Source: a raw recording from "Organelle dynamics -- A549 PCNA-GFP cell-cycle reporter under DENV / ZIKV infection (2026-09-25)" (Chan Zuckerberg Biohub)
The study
A549 human lung adenocarcinoma cells carrying endogenously tagged PCNA-GFP, a reporter of S-phase replication foci, were left uninfected or infected with dengue or Zika virus at MOI 5 (70,000 cells seeded per well), then imaged live in 3D on a combined label-free and light-sheet microscope.

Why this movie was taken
It is one of 33 fields of the dengue well, in a collection made to follow cell organisation and the cell cycle during infection; it was not chosen for what it shows. Left panel: PCNA-GFP fluorescence (white). Right panel: label-free phase of the same field, one plane. No channel reports which cells are infected. 91 frames, 30 min apart, from 3 to 48 h after infection; virus was added before the first frame. 0.227 µm per pixel. The fluorescence is a projection that may not span the cells' whole depth, reduced in size and shown at fixed contrast with gamma 0.55; the brightest parts can saturate. Bleaching, drift and focus are uncorrected. Fields of one well may overlap. Uninfected and Zika wells were filmed in the same way.

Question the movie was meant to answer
How, if at all, do the PCNA pattern, cell division, and cell shape and survival change over two days after exposure to dengue virus?

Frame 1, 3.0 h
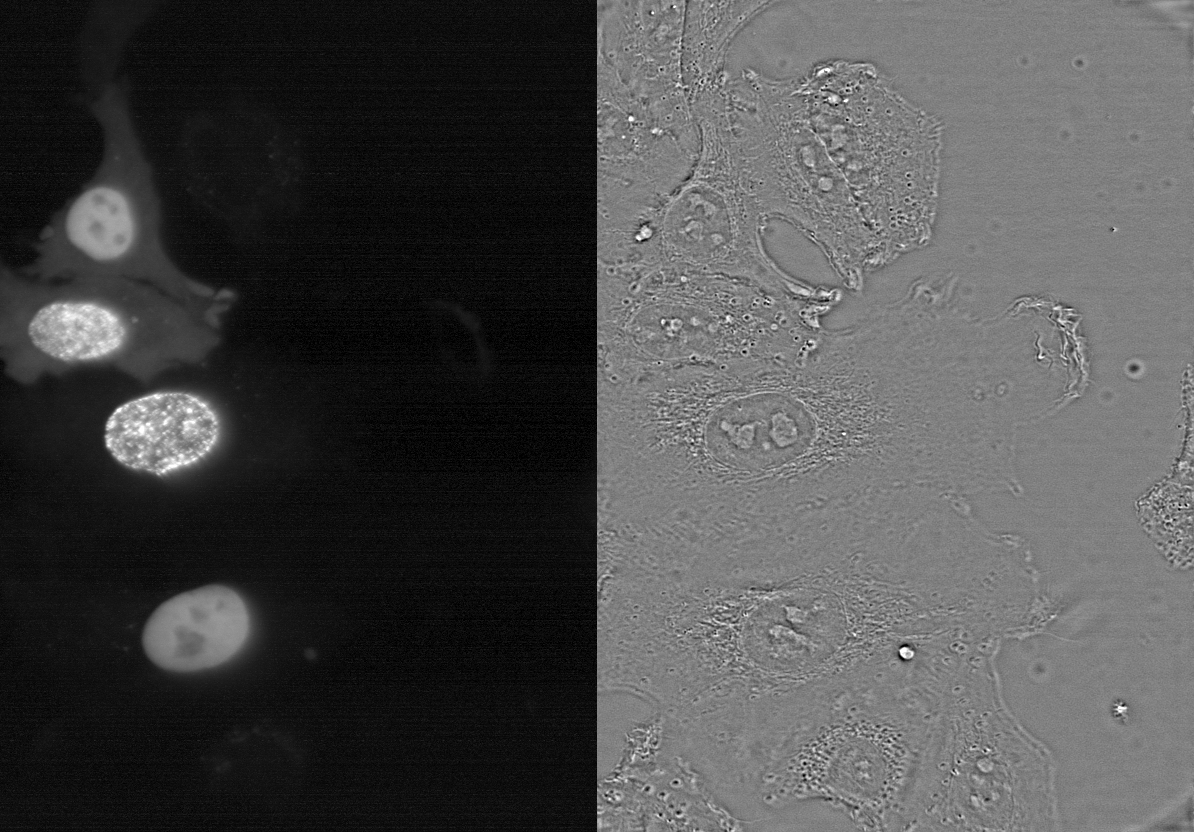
These A549 lung cancer cells report their own DNA replication through PCNA, the ring-shaped clamp that tethers polymerases to DNA. PCNA is spread through the nucleus in G1 and G2 and gathers into foci where forks cluster in S phase. Dengue is an RNA virus that replicates on ER membranes in the cytoplasm, so any effect on the PCNA pattern would have to be indirect, through stress, checkpoint or interferon signalling. The movie asks whether division, shape and survival then change.

At 3 h the cells look healthy, and their cell cycles are not synchronised. Two neighbouring nuclei are in S phase: one is filled with fine foci, suggesting early S, while the other has coarser foci that also line the nuclear rim, as in mid S. The other two bright nuclei hold diffuse PCNA excluded from the nucleoli, so they are in G1 or G2, which one frame cannot separate. Several cells seen in phase show little PCNA-GFP, so their cycle stage is unreadable. The cells are flat and attached, with filamentous organelles, probably mitochondria, around some nuclei and a ruffling edge facing open substrate. Virus is probably only entering or beginning translation, and nothing here shows which cells are infected.

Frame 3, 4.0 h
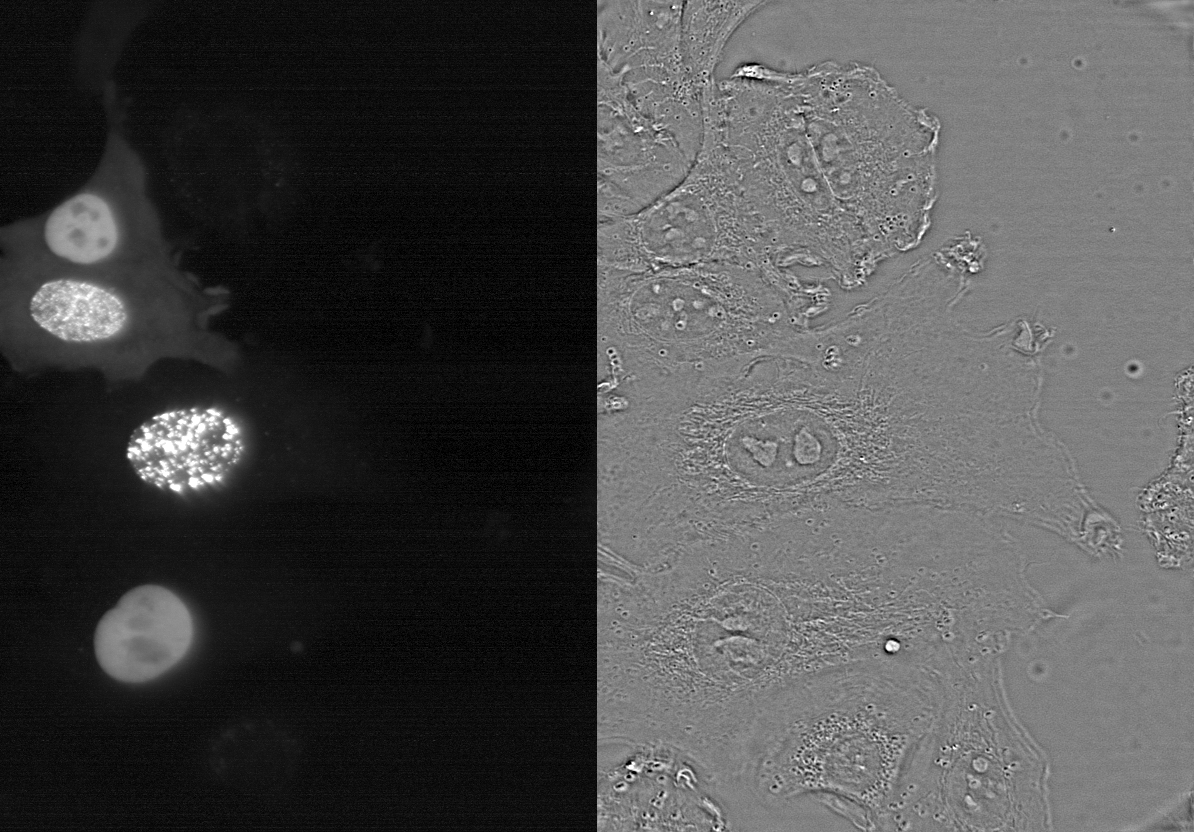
The cell that was in mid S is moving into late S. Its fine foci and rim lining break up into larger, brighter, well-separated clusters, already coarser at 3.5 h, while the nucleoplasm between them darkens. Late-replicating heterochromatin is copied in such clusters, and PCNA probably redistributes as forks in earlier-replicating DNA finish and release it. This ordered change within an hour argues against a replication block in this cell, though its infection status is unknown.

Its neighbour keeps dense fine foci, consistent with early S, which lasts for hours. The two diffuse nuclei remain without foci, so they are still in G1 or G2.

The late-S cell also stays motile: its broad lamella advances into open substrate and its ruffles shift from one large arc to several smaller sites, as actin-driven protrusion is redirected. The upper cells spread across the gap between them. No cell rounds up, divides or dies, so no damage is evident at 4 h.

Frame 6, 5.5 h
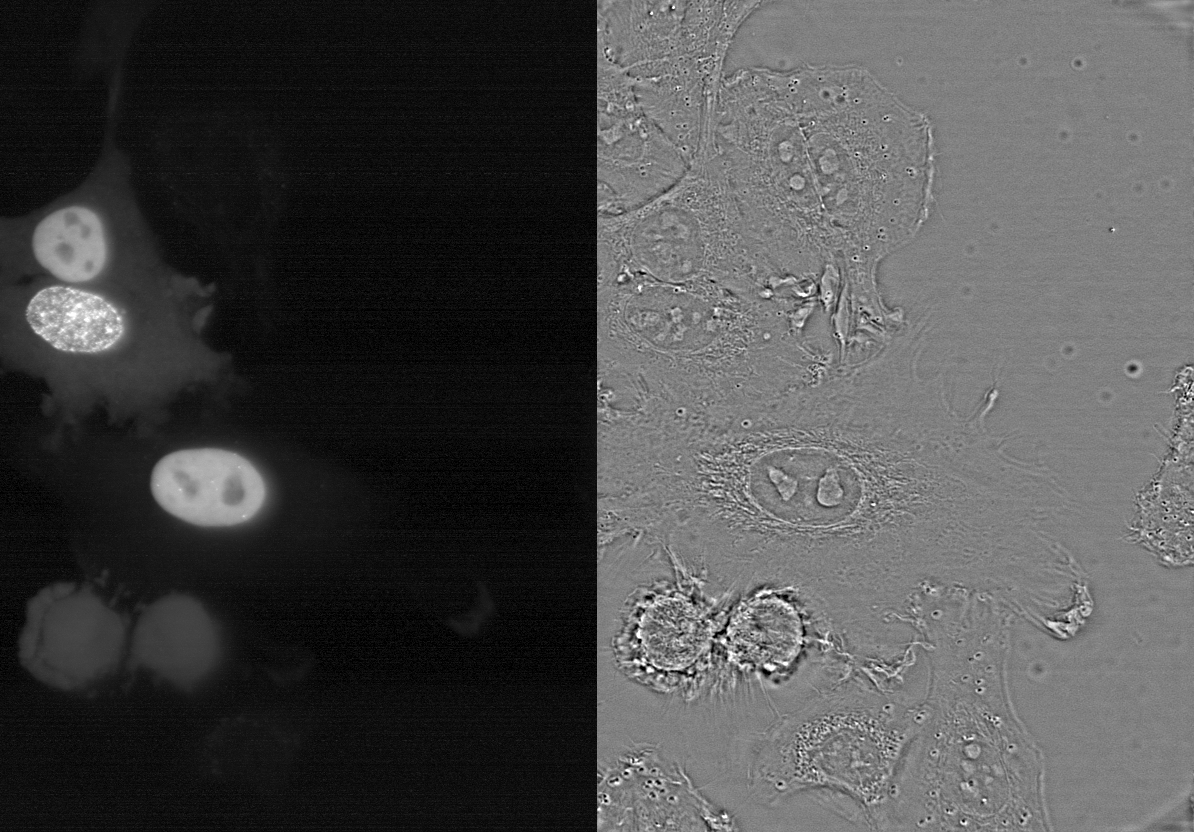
Two cells pass cell-cycle transitions, so neither S-phase exit nor division is blocked in them. The late-S cell finishes replication: between 4.0 and 4.5 h nearly all its clusters disappear and PCNA refills the nucleoplasm, excluded from the nucleoli. Clamps are probably unloaded as the last forks terminate, leaving a G2 nucleus. The few points still present at 5.5 h may be final replication sites or repair.

The lower diffuse nucleus can now be assigned to G2, because its cell divides. Its nuclear envelope has broken down by 5.0 h, letting PCNA dilute through the whole cell, which explains the dimming. The cell pulls in, leaving retraction fibres along its former footprint, and by 5.5 h it has cleaved into two rounded, blebbing daughters. PCNA still fills both, so nuclear import has not visibly resumed.

The early-S neighbour gains slightly coarser foci, consistent with progress toward mid S. Infection status remains unknown.

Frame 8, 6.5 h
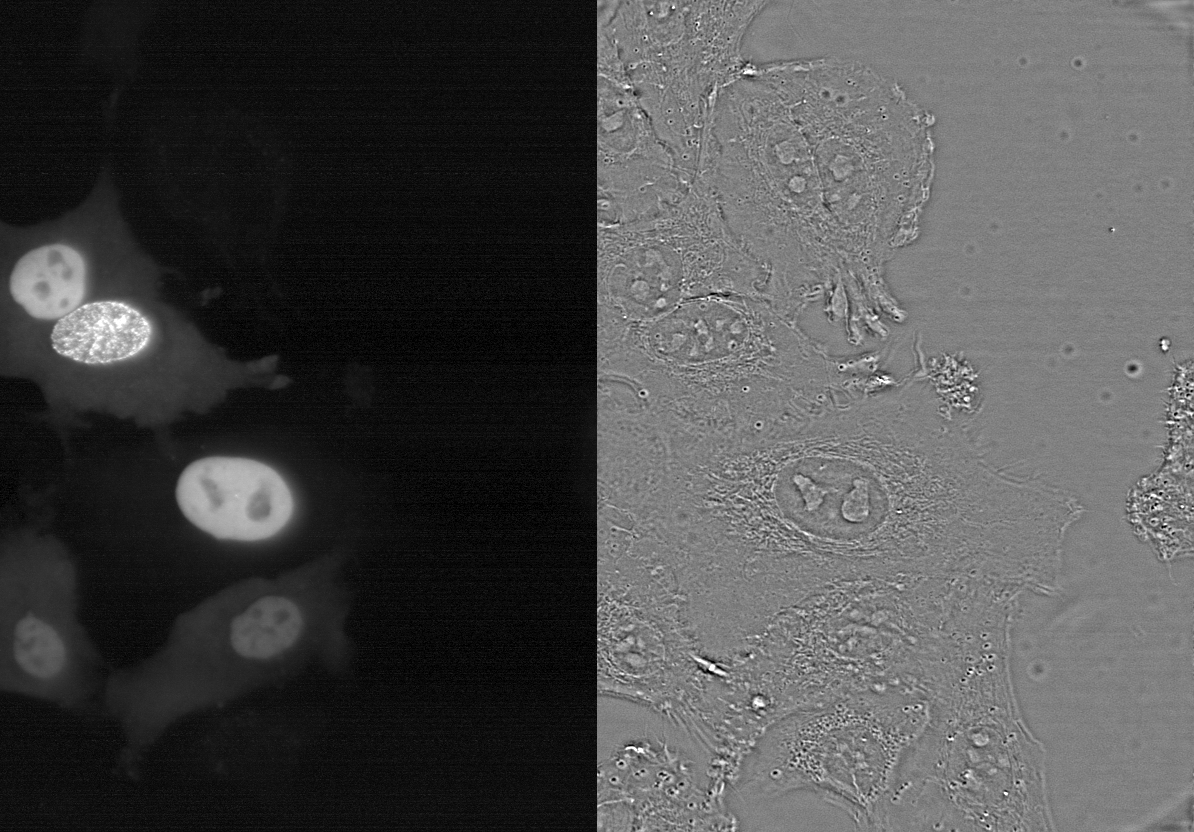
The division ends in two viable daughters that re-enter interphase. By 6.0 h both have flattened and elongated, a fast re-spreading as mitotic cortical tension relaxes and adhesions re-form. Their nuclear envelopes must have resealed, because PCNA is again more concentrated in the nucleus than in the cytoplasm. By 6.5 h the nucleus of the fully visible daughter is larger and its nucleoli stand out as PCNA-poor areas, so import and nucleolar reassembly are probably continuing. Much PCNA still remains cytoplasmic, and neither nucleus has foci, as expected in early G1. A refractile streak where the daughters meet may be the midbody or simply a ruffling edge.

The early-S neighbour now has denser, partly merged foci and a distinct rim lining, matching the mid-S pattern seen earlier in the other cell, so its replication programme is advancing. In the G2 cell, most residual points fade, which favours final replication sites or short-lived repair, and a broad lamella re-forms. No cell dies, but infection remains unreadable.

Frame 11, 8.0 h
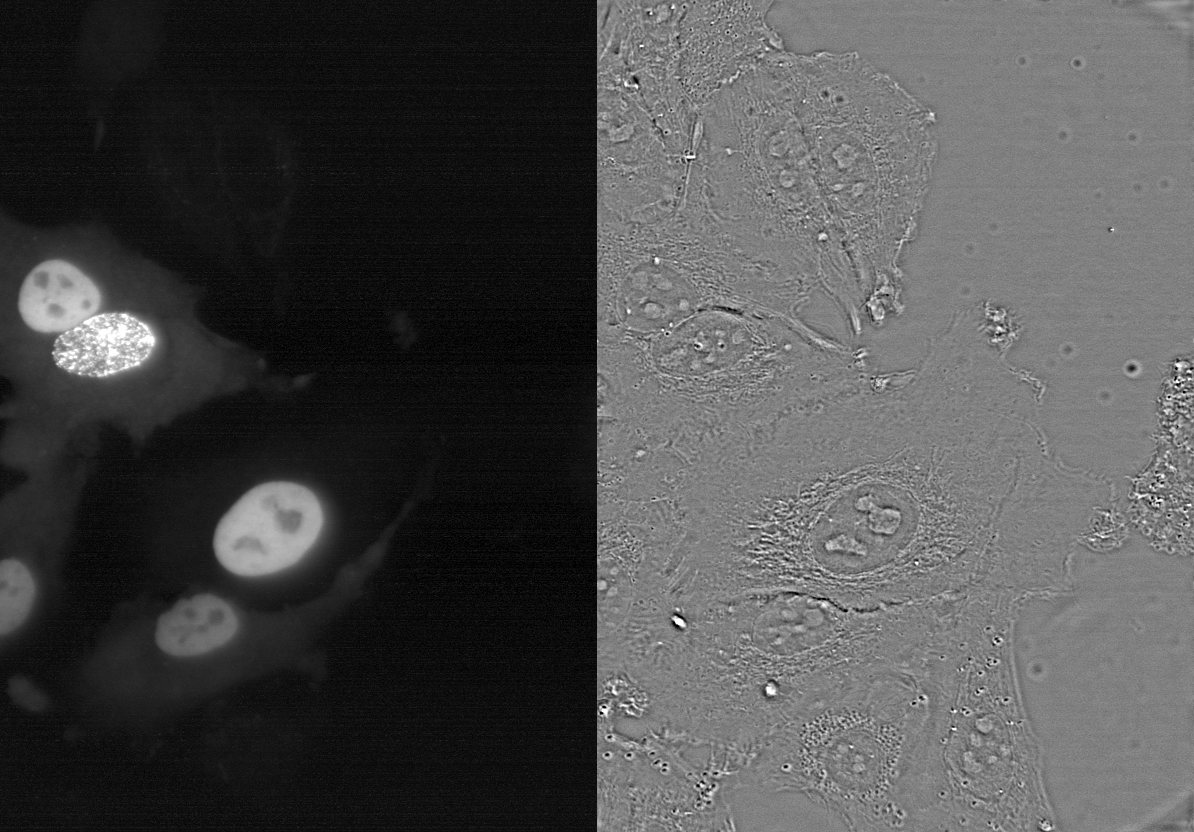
The daughters keep rebuilding their interphase nuclei and begin to migrate. PCNA becomes more concentrated in both nuclei and the nucleoli stay distinct, so import probably continues, though cell flattening and nuclear position could also affect brightness. Neither nucleus has foci, as expected in G1. The fully visible daughter draws its nucleus back and stretches a long, thin process along the edge of the G2 cell, where a sharp boundary forms between them. Its nucleus is briefly indented at 7.0 h, probably deformed by forces from this reshaping.

The mid-S neighbour's foci gradually become coarser and brighter with darker gaps, but have not resolved into the sparse clusters of late S; its replication is still advancing. The G2 cell loses its last clear point by 7.0 h, and then its nucleus turns within the cell, as the nucleolar axis shows, probably driven by cytoskeletal forces as the lamella spreads. About 3.5 h after S phase it has not entered mitosis, which is not unusual. The upper diffuse nucleus remains in G1 or G2. No cell dies.

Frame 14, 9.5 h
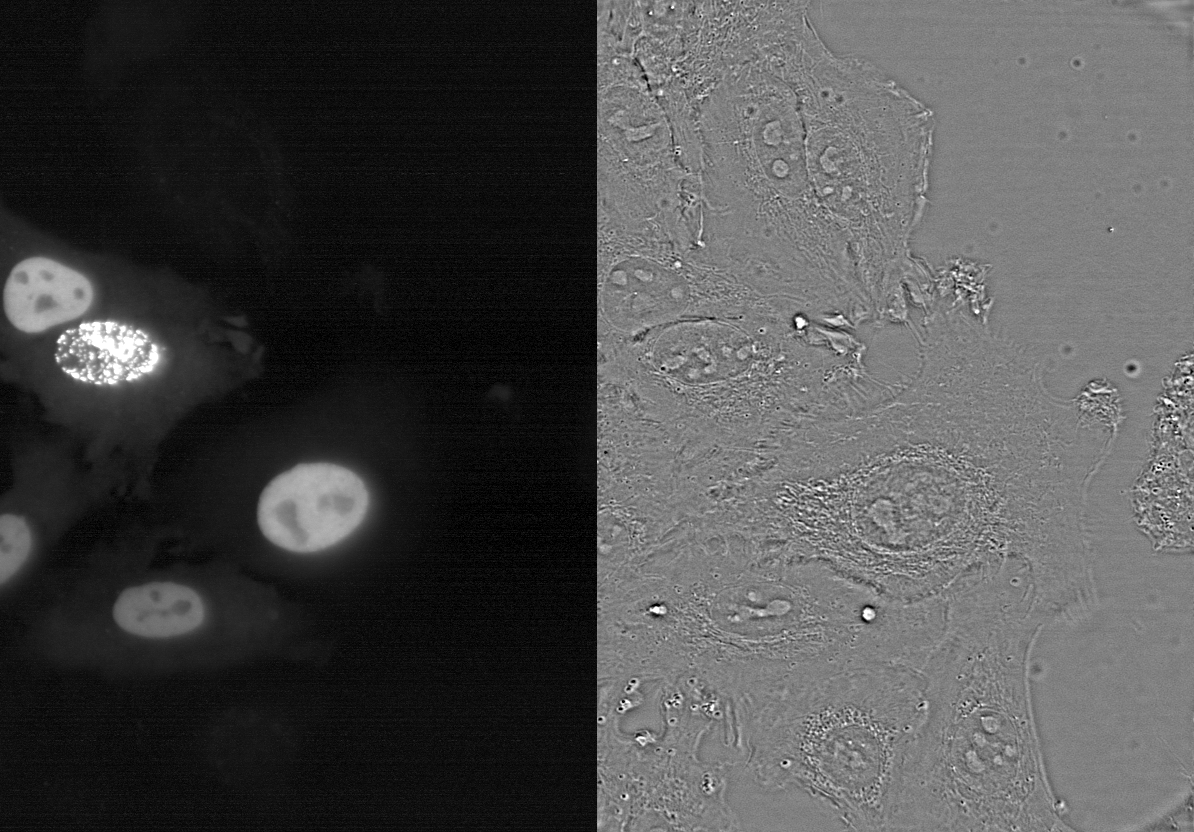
The S-phase cell crosses into late S. Its dense mid-S foci resolve step by step into larger, beaded clusters with dark nucleoplasm between them, and by 9.5 h the rim lining is also broken into separate spots. This matches the pattern its neighbour showed near 4 h, so replication is probably passing to late-replicating heterochromatin. About 6.5 h after its early-S pattern, nothing indicates arrest.

The G2 nucleus keeps turning in one direction, more than 90° in 1.5 h by its nucleolar axis, and shifts toward the open substrate. Its steady progress suggests cytoskeletal forces, perhaps dynein on microtubules or actin flow, rather than random wobble. Its PCNA remains diffuse and its nucleoli distinct, so it shows no sign of mitotic entry about 5 h after S phase.

The visible daughter loses its long process, mostly by 8.5 h, then shifts away from the G2 cell as it spreads and its nucleus elongates. Both daughters lack foci, consistent with G1. No cell divides or dies.

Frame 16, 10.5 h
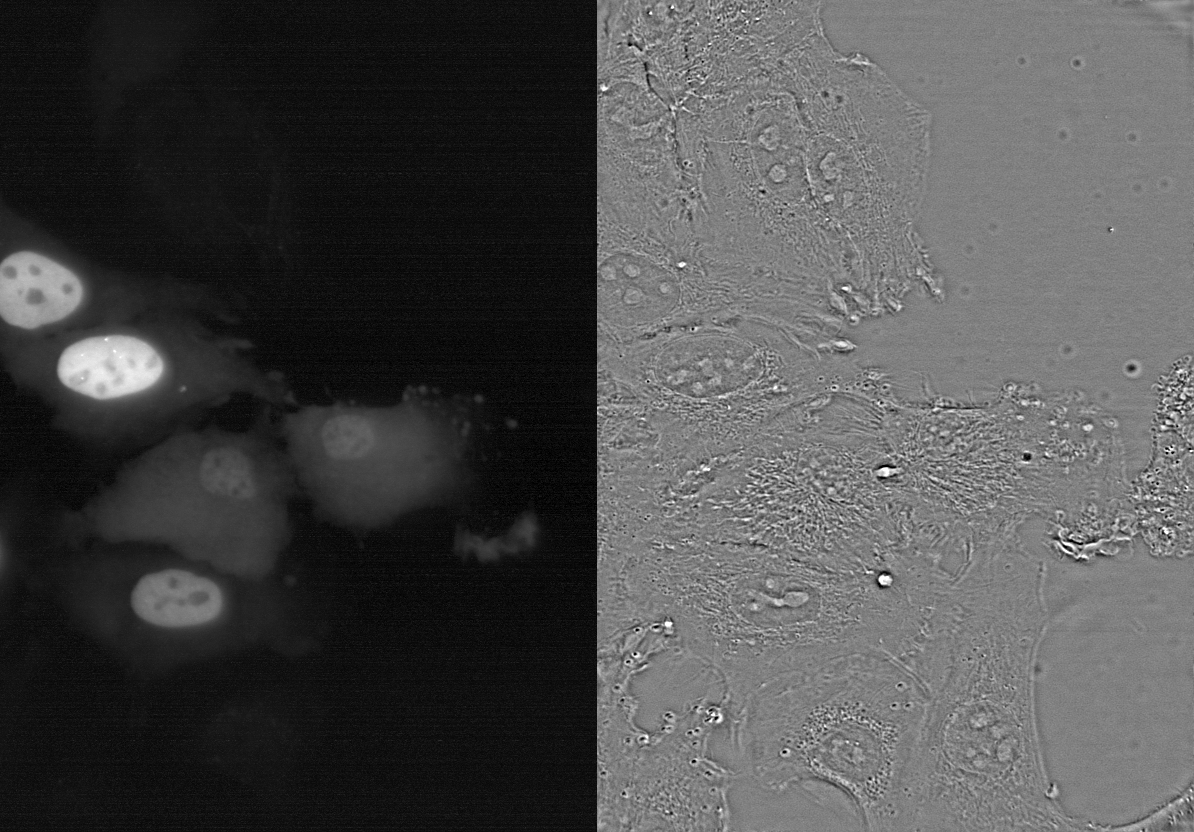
The G2 cell divides about 5.5 h after its last clusters dispersed, so G2 is not arrested in it. Its nucleus is intact at 9.5 h, yet by 10.0 h PCNA fills the whole contracted cell, which is held by retraction fibres. Two parallel PCNA-poor bands are probably separating chromosome sets in anaphase. Passing from an intact envelope to this stage within 30 min argues against a long spindle-checkpoint delay. By 10.5 h two daughters have flattened, with a refractile spot between them that is probably the midbody. Their small, mottled nuclei hold only slightly more PCNA than the cytoplasm, so import has just resumed. One daughter already ruffles into open substrate.

The late-S neighbour finishes replication. At 10.0 h it keeps sparse, large clusters while PCNA refills its nucleoplasm; by 10.5 h only a few points remain, so it is entering G2. Its S phase lasted at least 7 h, since it was already replicating at 3 h. The earlier daughters remain without foci. No cell dies, and infection status is still unknown.

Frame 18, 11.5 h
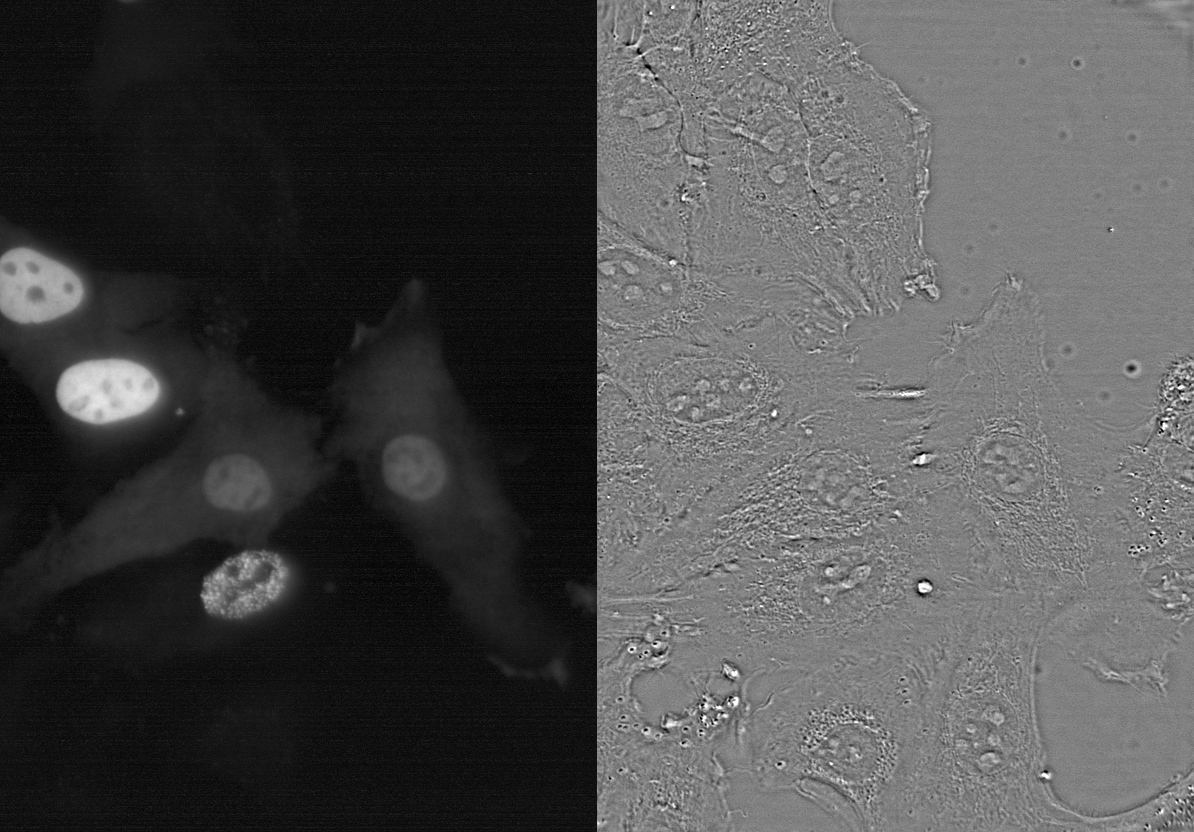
The visible daughter of the first division enters S phase, so the G1/S transition is open in this cell after virus exposure. Its PCNA is diffuse at 10.5 h, gathers into many fine foci by 11.0 h, and by 11.5 h forms brighter, discrete foci across the nucleus outside the nucleoli. The nucleoplasm between them darkens, probably because clamps loaded at firing origins deplete the free pool. Born around 5.5 h, the cell spent roughly 5.5 h in G1, with no sign of a checkpoint delay, though its infection status is unknown.

The newest daughters continue into G1: their nuclei enlarge and round up, and PCNA concentrates in them while the cytoplasm dims, consistent with ongoing import and cell spreading. They elongate in different directions and pull apart, one extending along open substrate. The refractile spot remains between them, so a midbody or its remnant probably persists.

The late-replicating cell loses its last clear points by 11.5 h, completing its entry into G2. No cell dies.

